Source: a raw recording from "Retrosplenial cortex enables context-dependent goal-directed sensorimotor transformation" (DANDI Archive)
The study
Thirsty head-fixed mice lick for water within 1 s of a brief (3 ms) single-whisker deflection, rewarded under only one of two background noises; licking after a 10 ms tone is always rewarded. The authors ask how context changes the flow of cortical activity from sensation to movement.

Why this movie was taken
One of many task sessions, not chosen for its content. Awake female, C57BL/6; exact line inferred, no laser listed. Widefield jRGECO1a fluorescence of left dorsal cortex through the skull; brighter means more population calcium, but blood volume and movement also alter brightness. One dF/F panel, grey from -3.4% to +9.1%, relative to each pixel's 25th percentile; no haemodynamic, motion or bleaching correction. Single cells unresolved. Anterior right, lateral up, midline along the bottom; top right corner is outside the brain. 27.8 µm pixels; 200 frames, 0.15 s each (15 raw frames averaged), 0-29.85 s. Pink noise (whisker rewarded). Events: whisker 2.9 s, first lick ~3.5 s, water; no-stimulus trial 11.1 s, no lick response; tone 21.2 s, first lick ~21.8 s, water; other movements unlisted. Approximate atlas positions (x from left, y from top, %): whisker S1 (36,42), whisker S2 (34,26), auditory (26,18), tongue/jaw S1 (61,41), tongue/jaw M1 (74,52), anterolateral motor (80,66), whisker M1/M2 (70,81), retrosplenial (43,90).

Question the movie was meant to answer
Does cortical fluorescence change around whisker, tone and no-stimulus trials or at other times, and if so where and when?

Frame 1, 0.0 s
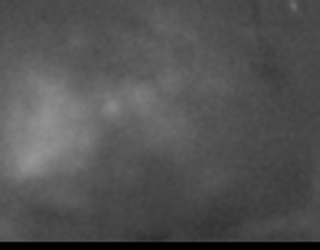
The dorsal cortex of a thirsty, awake mouse is about to turn a brief whisker deflection into a lick. Whisker input normally reaches the barrel field (whisker S1) through brainstem and thalamus. S1 excites whisker S2 and whisker motor cortex, while tongue and jaw areas and anterolateral motor cortex help plan and drive licking. Sound enters through auditory cortex. jRGECO1a brightens as spiking and synaptic input raise calcium, so each patch reports a summed population, probably weighted toward superficial layers and neuropil, with blood volume and movement mixed in. Pink noise marks whisker licks as rewarded. The whisker, tone and no-stimulus trials can separate sensory responses from activity linked to licking and reward.

Nearly three seconds before the whisker stimulus, the cortex is already unevenly active. The strongest signal covers posterolateral cortex, roughly where visual areas lie, and a small focus sits close to the whisker S1 position with weaker patches just anterior to it. Frontal and tongue/jaw motor areas stay near their low baseline, so this is not a brain-wide, lick-like state. The posterior signal is probably spontaneous or arousal-related activity, and the barrel focus could reflect self-generated whisking, but neither behaviour is listed and a slow vascular contribution is possible.

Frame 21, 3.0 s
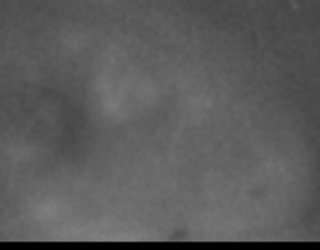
The cortex has just received the whisker deflection, and the response is distributed and fairly weak. About 0.1 s after the stimulus, and before the first lick, whisker S1 has brightened by about 1.6%, with a band running laterally toward whisker S2. The two areas are reciprocally connected, and in other whisker-detection work the deflection first excites focal whisker S1 and S2 (PMC8285666), so this fits a sensory response. The same S1 spot was lit from 0 s to about 1.4 s without a stimulus, so the timing supports an evoked response more than the location does.

Medial cortex rises by as much, from retrosplenial to whisker motor cortex. This could be spread of whisker activity, early lick preparation or a movement-linked change that began just before the stimulus, although the skull edge shows no displacement yet. A haemodynamic response to the deflection would probably be too slow.

Before the stimulus, activity kept shifting. Posterolateral cortex waned unevenly and is now low. A patch near tongue/jaw S1 built up from 0.6 s, peaked at 0.9 s and collapsed at 1.5 s together with whisker S1 and visual cortex, perhaps after an unlisted orofacial movement. A separate focus just anterior to whisker S1 lit at 2.7 s, before the deflection, and is fading now, so it is not part of the response.

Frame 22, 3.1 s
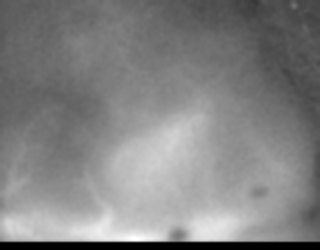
The cortex has moved within 0.15 s from a modest whisker-area response to widespread activation, about 0.25 s after the deflection and some 0.3 s before the first lick. Retrosplenial and medial frontal cortex beside whisker M1/M2 brighten most, to about 7% along the midline. A second zone, almost as strong, runs from medial parietal cortex toward tongue/jaw S1, probably covering limb and trunk S1. Whisker S1 and S2 rise little and no longer stand out, while anterolateral motor cortex brightens only moderately. Lateral cortex around the auditory area also reaches nearly 3%, with no listed tone, so a rise there is not specific to sound.

This pattern is probably more than sensory spread. Limb and trunk involvement suggests that the mouse is starting to whisk, brace or shift posture as it prepares to lick, with arousal recruiting the midline areas. Preparation and early movement cannot be separated here, because no body movements are listed; in a delayed version of the task, motor, posterior parietal and limb/trunk cortex all rose before the response (PMC8285666). The speed favours calcium over a blood-volume response to the whisker, but the vessel-like edges in posterior cortex suggest that brain movement adds some of the contrast.

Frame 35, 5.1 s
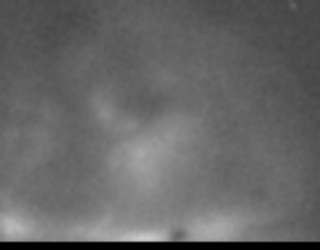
The cortex peaks just before the first lick and then quiets over about 1.5 s, with areas peaking and dropping out at different times. Retrosplenial cortex, whisker M1/M2 and probable limb S1 reach their maximum at 3.3 s, limb S1 at about 8.5%, which suits preparation or body movement ahead of the lick. Tongue/jaw and anterolateral motor cortex peak one step later, around 3.5 s and at about 5%, when a focus also appears close to tongue/jaw S1, fitting orofacial contact or feedback as licking begins. By 3.8 s that focus has broadened into a lateral frontal band. Whisker S1 remains inconspicuous.

The frontal band fades by about 4.5 s, but probable limb S1 persists past 4.8 s, suggesting continued posture or paw movement; ongoing licking is likely but unlisted. Vessel-like edges are strongest at 3.3-3.5 s, so movement contributes there, and a delayed rise in blood volume could deepen the later dimming.

A posterolateral visual-area patch brightens briefly near 4.4 s. By 5.1 s a focus near whisker S1 returns with no listed stimulus, perhaps from self-generated whisking, again showing that this location alone does not identify an evoked response.

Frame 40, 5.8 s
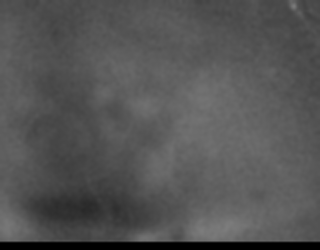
The medial posterior cortex falls quiet abruptly while frontal and tongue/jaw areas stay nearly level, so the post-lick decline is regional. Midline activity from retrosplenial to medial frontal cortex has already weakened by 5.4 s, and probable limb S1 fades gradually. The whisker S1 focus persists until about 5.6 s and is nearly gone by 5.8 s, without a listed stimulus; this fits a bout of self-generated whisking, though whisking is unlisted. A visual-area patch rises and fades around 5.6 s.

Retrosplenial and adjoining medial visual cortex dim at 5.7 s, then drop about 1% below baseline within one 0.15 s step, as lateral visual cortex also falls back. Synchronous loss of spiking and synaptic input could produce this, perhaps as movement or arousal ends. The speed does not rule that out, because jRGECO1a signals have been measured to halve in about 0.1-0.4 s in mouse cortex (PMC6181368). The skull edge flickers at this moment, so a small movement is possible, but no displaced vessel edges appear inside the cortex. Blood volume raised by the earlier activity could deepen the trough. The steadier frontal signal argues against a field-wide illumination change.

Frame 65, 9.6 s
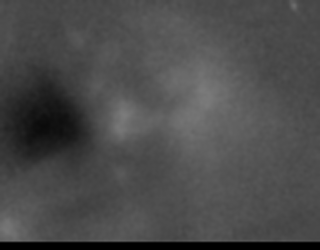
The visual cortex is now swinging between quiet and active states with no listed task event. Posterolateral cortex, probably centred on primary visual cortex, sinks below baseline from 6.0 s, reaches the display floor at 6.6-6.8 s, is still low at 7.2 s, is bright by 7.8 s, then fades until it is deeply dim again at 9.6 s. Similar angular borders in both dim phases suggest neurons within one cortical area falling silent together, as recurrent and thalamic drive rises and falls during quiet wakefulness; a visual or arousal input is possible. Blood volume raised by the 7.8 s activity could deepen the second trough.

The somatosensory face region follows its own course: it dims anterior to whisker S1 at 7.8 s, then brightens near tongue/jaw S1 by 8.4 s and stays moderately raised, with small barrel-field foci. This could reflect spontaneous activity or unlisted face movement.

Retrosplenial cortex had recovered by 6.5 s, while visual cortex beside it was still falling. Such area-confined troughs make regional silencing the likelier cause of its 5.8 s drop too.

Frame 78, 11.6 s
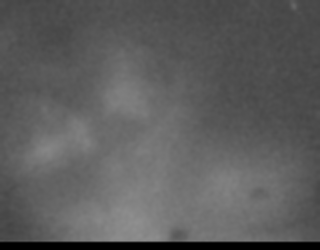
The visual cortex leaves its silent state quickly. Its deep trough at 9.6 s is nearly filled by 9.9 s, which suits neurons resuming firing together and weakens my suggestion that raised blood volume added much to it. Smaller troughs return at its posterior and medial edge at 10.5 and 10.9 s, so only part of the area falls quiet.

Whisker S1 brightens at 10.5 s, before the no-stimulus trial, and tongue/jaw S1 has a small focus by 10.9 s. As the trial begins, at 11.1 s, patches in visual cortex, whisker S1 and tongue/jaw S1 are already lit, and they fade by 11.3 s. None has a listed cause; self-generated whisking or face movement is possible.

About 0.45 s after trial onset, at 11.6 s, retrosplenial, medial parietal and whisker M1/M2 cortex rise together, with patches in visual cortex and near whisker S1, while anterolateral motor cortex rises little. Retrosplenial cortex reaches about 3%, roughly half its 3.1 s level. With no stimulus, no lick response and no displacement at the skull edge, this probably reflects arousal or a small unlisted movement; the medial part of the 3.1 s pattern therefore need not signal whisker input or licking.

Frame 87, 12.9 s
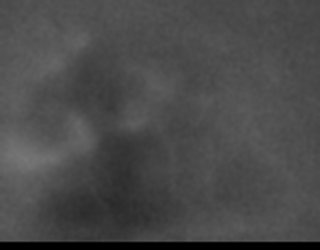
The cortex loses the coordinated medial activity of the no-stimulus trial and breaks into local patches that rise and fall separately. Retrosplenial and whisker M1/M2 cortex fade first, while medial parietal cortex holds on until about 12.0 s, when visual cortex flares briefly. Small foci in and just medial to the barrel field follow at 12.3-12.4 s. With no listed stimulus, self-generated whisking or spontaneous activity could explain them.

Silence then moves through somatosensory cortex. A trough just anterior to whisker S1 at 12.6 s has largely refilled by 12.9 s, when whisker S1 itself is dim. Over the same 0.3 s retrosplenial, medial parietal and medial visual cortex also sink, to about 1% below baseline, while a crescent of posterolateral visual cortex stays active. These patchy, rapid changes suggest local loss of recurrent or thalamic drive during quiet wakefulness. Blood volume raised by the 11.6 s activity could deepen the medial trough, but its speed and the weaker dimming of whisker M1/M2 argue against that as the main cause.

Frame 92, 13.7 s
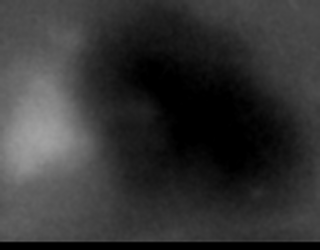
The frontal and somatosensory cortex falls into the broadest silence so far, while visual cortex stays active. Retrosplenial and medial visual cortex have largely refilled by 13.2 s, and posterolateral visual activity has strengthened. A focus just anterior to whisker S1 flares at 13.2 s and is weaker but still visible at 13.5 s, with no listed stimulus; self-generated whisking is possible.

Two separate troughs come first, anterolateral to the barrel field and near tongue/jaw M1 and anterolateral motor cortex at 13.3 s. By 13.5 s the dimming is more diffuse, and within the next 0.15 s one deep trough spans tongue/jaw S1, probable limb S1 and tongue/jaw M1, reaching anterolateral motor cortex; its core lies below the display floor. Whisker S1 and whisker M1/M2 dim less.

Neurons here probably lost recurrent and thalamic drive together, as in the cortical down states recorded in awake mice during quiet wakefulness (PMC5444901). The local precursors favour this over a blood-volume change, and the final fall is not too fast for jRGECO1a, whose signal halves in about 0.1-0.4 s in mouse cortex (PMC6181368). Visual cortex is at its brightest of this stretch in the same moment, which argues against shading of the skull, and no displaced edges point to brain movement.

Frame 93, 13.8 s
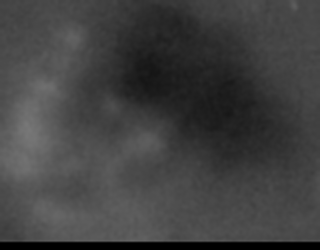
The frontal and somatosensory cortex starts to come out of its silence within one 0.15 s step, and it does so unevenly. Medial parietal cortex, whisker M1/M2 and most of probable limb S1 return toward baseline, with a weak focus anteromedial to the barrel field and a fainter one in whisker S1 itself. A shallower trough persists from just anterior to whisker S1 through tongue/jaw S1 to tongue/jaw M1, nearly 2% below baseline, while anterolateral motor cortex has come back about two thirds of the way. Medial neurons have probably resumed firing first, with the face areas still short of recurrent or thalamic drive. The fast rise suits calcium better than draining blood.

Visual cortex moves the opposite way: its activity weakens and retreats to a posterolateral strip, with a small focus near auditory cortex despite no listed tone. These opposed changes favour separate local networks switching state over any field-wide change in light or blood volume.

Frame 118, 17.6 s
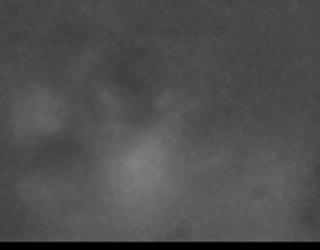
The cortex takes about a second to climb out of its frontal silence, and then quiet and active states keep trading places. Retrosplenial, medial parietal and medial visual cortex drop by 14.1-14.4 s, so the medial recovery at 13.8 s was brief, and a second deep trough centred on whisker S1 follows at 14.6 s. A posterolateral visual patch is bright at 14.4 s and deeply dim by 14.9 s, when most other areas are refilling. Such alternation suggests that local networks lose and regain recurrent or thalamic drive in turn, and argues against a shared illumination or blood-volume change.

Whisker S1 and the lateral edge of probable limb S1 hold distinct foci at 15.0 s. At 15.5 s retrosplenial, medial parietal and barrel-field cortex rise together for a single step, then nearly all areas settle near baseline by 15.6 s. Activity returns near whisker S2 and tongue/jaw S1 at 16.4 s, a trough crosses whisker S1 at 16.7 s, and tongue/jaw S1 is broadly raised at 17.0 s.

Visual cortex then flares strongly at 17.1-17.3 s, to about 4%, while probable limb S1 is silent; by 17.6 s this has reversed, with medial parietal cortex strongest and whisker M1/M2 modestly raised. With no listed event, face movement or arousal could contribute; this again shows that task-like areas activate without a stimulus.

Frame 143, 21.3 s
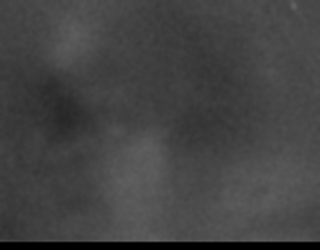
The cortex has just received the tone, and the clearest response is in auditory cortex. This area was dim at 20.7-20.9 s and brightens locally by about 0.8% some 0.1 s after tone onset, 0.5 s before the first lick. Place and timing fit sound-driven thalamic input, although the rise is modest and a weak focus arose nearby at 13.8 s without a tone. Medial parietal cortex and, more weakly, whisker M1/M2 are also raised, but both were so before the tone; arousal or early movement could contribute. Tongue/jaw S1 and anterolateral motor cortex show no clear rise above baseline, so no strong frontal lick-related activity is evident yet.

Before the tone, local networks kept switching. The anterior part of visual cortex and then the lateral part of probable limb S1 fell silent at 17.9-18.1 and 18.8 s. A compact focus just anterolateral to whisker S1 lit brightly at 18.9-19.1 s, was gone one step later and returned briefly at 21.0 s, all without a stimulus. Tongue/jaw S1 activated broadly at 20.1-20.3 s, perhaps with face movement, then a deep trough occupied its anterior part by 20.9 s. That trough is only partly refilled, while posterolateral visual cortex has newly fallen silent, so the tone reaches a cortex still partly in down states.

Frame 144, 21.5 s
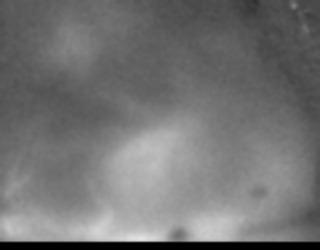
The cortex moves within 0.15 s from a local auditory response to near-global activation, about 0.25 s after the tone and some 0.3 s before the first lick. Retrosplenial and medial frontal cortex beside whisker M1/M2 brighten strongly, and medial parietal cortex extending into probable limb S1 rises just as much, each to about 5.5%. Auditory cortex brightens further, to nearly 3%, but no longer dominates and is no higher than it was after the whisker deflection. Anterolateral motor cortex rises moderately, while whisker S1 and tongue/jaw S1 rise less.

This closely repeats the 3.1 s pattern, so most of it is probably not modality-specific. Arousal, lick preparation and early body movement could all drive it; the partial medial activation on the unlicked no-stimulus trial favours some contribution from the first or last. The posterolateral visual trough and the one anterior to the face area largely fill together, as expected if arousal ends local down states. Sharp vessel-like spots near the midline and whisker M1/M2 suggest brain movement adds contrast, but a tone-driven blood-volume change would probably be slower.

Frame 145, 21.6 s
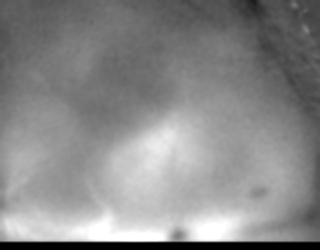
The cortex keeps ramping up about 0.4 s after the tone and some 0.2 s before the first lick, while the auditory response stops growing. Auditory cortex holds level at nearly 3% and stands out less as its surroundings catch up, as expected when a 10 ms tone gives only brief thalamic drive. Retrosplenial and medial frontal cortex now reach the top of the display range, so their true peak is hidden.

Probable limb S1 brightens strongly, with a fairly sharp border toward whisker S1, which stays comparatively dim. That border suggests limb neurons driven as an area, probably by paw or posture adjustment before licking, rather than a uniform blood-volume or illumination change. Tongue/jaw S1 and anterolateral motor cortex rise moderately, fitting lick preparation or early face movement. Posterior visual cortex, partly silent at 21.3 s, is now moderately active, as if arousal or movement is recruiting it too. Vessel-like streaks posteriorly and near the midline still indicate some brain movement.

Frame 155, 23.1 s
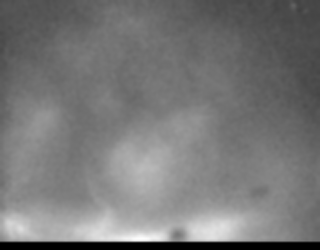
The cortex carries its lick-related activation through the first lick at about 21.8 s, then quiets area by area. A focus just posterolateral to tongue/jaw S1 is already distinct at 21.75 s, as the first lick begins, blurs at 21.9 s as activity spreads into a lateral frontal band, and stands out again at 22.1-22.2 s, fitting repeated orofacial contact or feedback. Anterolateral motor cortex rises together with tongue/jaw cortex to about 5%, and the auditory patch has largely faded.

Probable limb S1 dips at 22.1-22.2 s and peaks again at 22.4 s, suggesting a renewed paw or posture adjustment, while whisker S1 stays dim. The frontal band and orofacial focus fade over the next 0.4 s. Probable limb S1 lasts longer, its posterior part, perhaps trunk or hindlimb, fading last. Midline areas are weaker but still bright at 23.1 s. Displacement-like texture at the skull edge is gone by 22.8 s, so movement probably added to the earlier signal.

Visual cortex dims during licking, then gains a posterolateral patch at 23.1 s, much as after the whisker trial, so this late sequence probably follows licking and reward rather than stimulus type.

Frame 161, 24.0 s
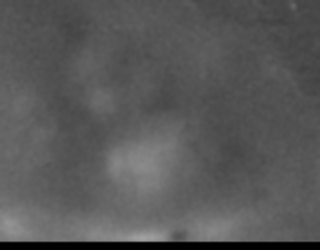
Probable limb S1 holds on, and briefly recovers, while most of the lick-related state winds down. Its posterior focus, which I had described as fading, regains about 0.5% by 23.3-23.4 s, and an arm extends anterolaterally, probably from hindlimb or trunk toward forelimb cortex. Somatosensory feedback from renewed paw or posture adjustment could cause this small rise, though no body movement is listed. The arm outlasts the posterior peak until about 23.9 s, then nearly disappears by 24.0 s, leaving a weaker posterior focus.

Midline retrosplenial and medial frontal cortex decline more gradually until 23.7 s, then fade quickly, as if arousal or movement drive is easing; nearly every area falls by about 1% in the same step, so the drop could include some movement or blood-volume change. Tongue/jaw and anterolateral motor areas show no renewed lick-like rise.

Posterolateral visual cortex loses its patch by 23.4 s, falls into a local trough at 23.6 s and largely refills by 23.7 s, suggesting that brief down states are returning as the cortex quiets. A small focus beside whisker S1 appears by 24.0 s without a listed stimulus.

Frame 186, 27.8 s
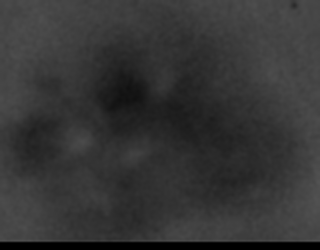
The cortex goes from the last of its lick-related state back to alternating local silence. Retrosplenial, medial frontal and medial parietal cortex brighten again together at 24.3-24.5 s, medial parietal to about 4%, so the decline at 24.0 s was not the end of this state; consumption or grooming might prolong it, but neither is listed. Medial parietal cortex then dims by 25.5 s with faint vessel outlines around it, so a slow blood-volume change probably contributes, while the midline stays raised until 25.8 s. A last retrosplenial rise comes at 26.0 s. By 26.6 s midline activity is gone, with a trough in posterior retrosplenial cortex that refills by 27.2 s.

Local networks switch meanwhile: two foci near whisker S2 and toward auditory cortex appear at 25.2 s without a stimulus, visual cortex falls deeply silent at 25.8 s and rebounds by 26.4 s, and tongue/jaw S1 brightens at 27.0-27.2 s.

By 27.8 s a broad trough runs from whisker S1, its deepest part, through tongue/jaw S1 to tongue/jaw M1, beside a separate visual trough. Unlike at 13.7 s, the barrel field is hit hardest. Small active islands remain medial and posterior to it, favouring lost recurrent or thalamic drive over a uniform vascular or illumination change, though slow blood-volume effects could deepen it.

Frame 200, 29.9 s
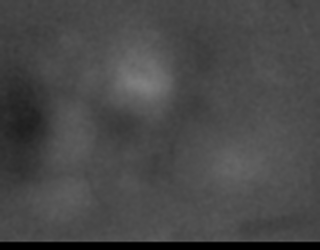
The cortex ends the movie in its most vigorous run of alternating silence, with no listed event. A compact focus just anterolateral to whisker S1 flashes at 27.9 s inside the spreading trough. Visual cortex is deeply dim at 28.1 s, bright in its posterior part and near posterior retrosplenial cortex at 28.5 s, dim at 28.7-28.8 s, refilled by 29.1 s and dim again by 29.3 s. These reversals, roughly two per second, suggest slow, delta-like up and down states, probably as arousal wanes, and fit blood volume poorly.

Somatosensory cortex keeps different time: a trough around a small active island just anterior to whisker S1 at 28.5 s becomes a broad silence by 29.1 s, reaching frontal motor areas. At 29.3-29.4 s this grows into the deepest and widest silence of the movie, sparing mainly the midline and lateral margins; about two thirds of the imaged field is strongly dim at 29.3 s, and the core from whisker S1 through limb and face to tongue/jaw M1 lies below the display floor. By 29.6 s medial and frontal parts have recovered, leaving an arch from whisker S1 through tongue/jaw S1.

By 29.9 s the arch has refilled and neurons just anterolateral to whisker S1 rebound brightly, perhaps from resumed recurrent or thalamic drive or self-generated whisking. Whisker S1 rises more in this last step than it did after the deflection, so attributing its whisker response confidently needs many trials.

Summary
The dorsal cortex of this mouse switches between two modes: local, alternating activity in quiet periods, and widespread activation around rewarded licks. Whisker S1 and a band toward whisker S2 brightened modestly at 3.0 s, about 0.1 s after the deflection; auditory cortex brightened at 21.3 s, about 0.1 s after the tone. Within 0.15 s of each response, retrosplenial, medial frontal and medial parietal cortex rose together, before the first lick. Probable limb S1 sharpened and peaked with the midline just before licking at 3.3 s, and a focus appeared close to tongue/jaw S1 as licking began, while whisker S1 stayed comparatively dim (21.6 s). Activity wound down area by area, ending by about 5.8 s after the whisker trial and 26.6 s after the tone. The unlicked no-stimulus trial had only a partial medial rise (11.6 s). Between trials, local networks repeatedly fell silent and refilled: medial posterior cortex at 5.8 s, face and frontal cortex at 13.7-13.8 s, and visual and somatosensory cortex at 27.8-29.9 s, with the deepest and widest silence at 29.3-29.4 s.

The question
This movie answers it partly. Fluorescence clearly changes around the whisker and tone trials: local sensory rises (3.0, 21.3 s) precede near-global activation, strongest along the midline and in probable limb S1 (3.1, 21.5-21.6 s), and orofacial activity around the first lick (3.5, 21.8-22.2 s). The no-stimulus trial shows a weaker medial rise (11.6 s). Large unprompted changes also occur (0.0, 5.8, 13.7, 17.1, 29.4, 29.9 s). Neither sensory response is secure from one trial: the whisker S1 site also lit without stimuli, and auditory cortex rose as high after the deflection (3.1 s) as after the tone (21.5 s). The global pattern is not proof of licking either, since a very similar limb and midline pattern appeared in another mouse's recording with no lick response to the whisker. One trial of each kind cannot separate sensation, lick preparation, arousal and movement. With only the rewarded noise shown, context is untested. Uncorrected blood volume and brain movement remain contributors: in a calcium-insensitive control mouse, changes around a lick reached about 2-4%, against roughly 8% here in limb S1 and along the midline.

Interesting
First, silence stays within areas and alternates: face and frontal cortex is deeply dim at 13.7 s while visual cortex is active. These could be local down states during waking. I am moderately confident, because rapid refilling fits blood volume poorly, no displacement accompanies the 13.7 s trough, and area-by-area changes were slower and weaker in the calcium-insensitive control. Simultaneous electrophysiology, haemodynamic correction and pupil tracking would test this.

Second, the tone met partly silent cortex at 21.3 s, and the troughs largely filled together by 21.5 s. Arousal or movement could end local down states, and prior state might alter detection. Confidence is low from one trial; sorting many trials by pre-stimulus activity, pupil and outcome would test it.

Third, probable limb S1 activates strongly with a sharp border against the dimmer whisker S1 (21.6 s), peaks again at 22.4 s and outlasts the face and frontal areas to 24.0 s. Paw or posture feedback may contribute much of the lick-related signal. I am fairly sure of the pattern, less of its cause. Paw video, functional mapping of limb S1 and comparison of trials with and without limb movement would help.

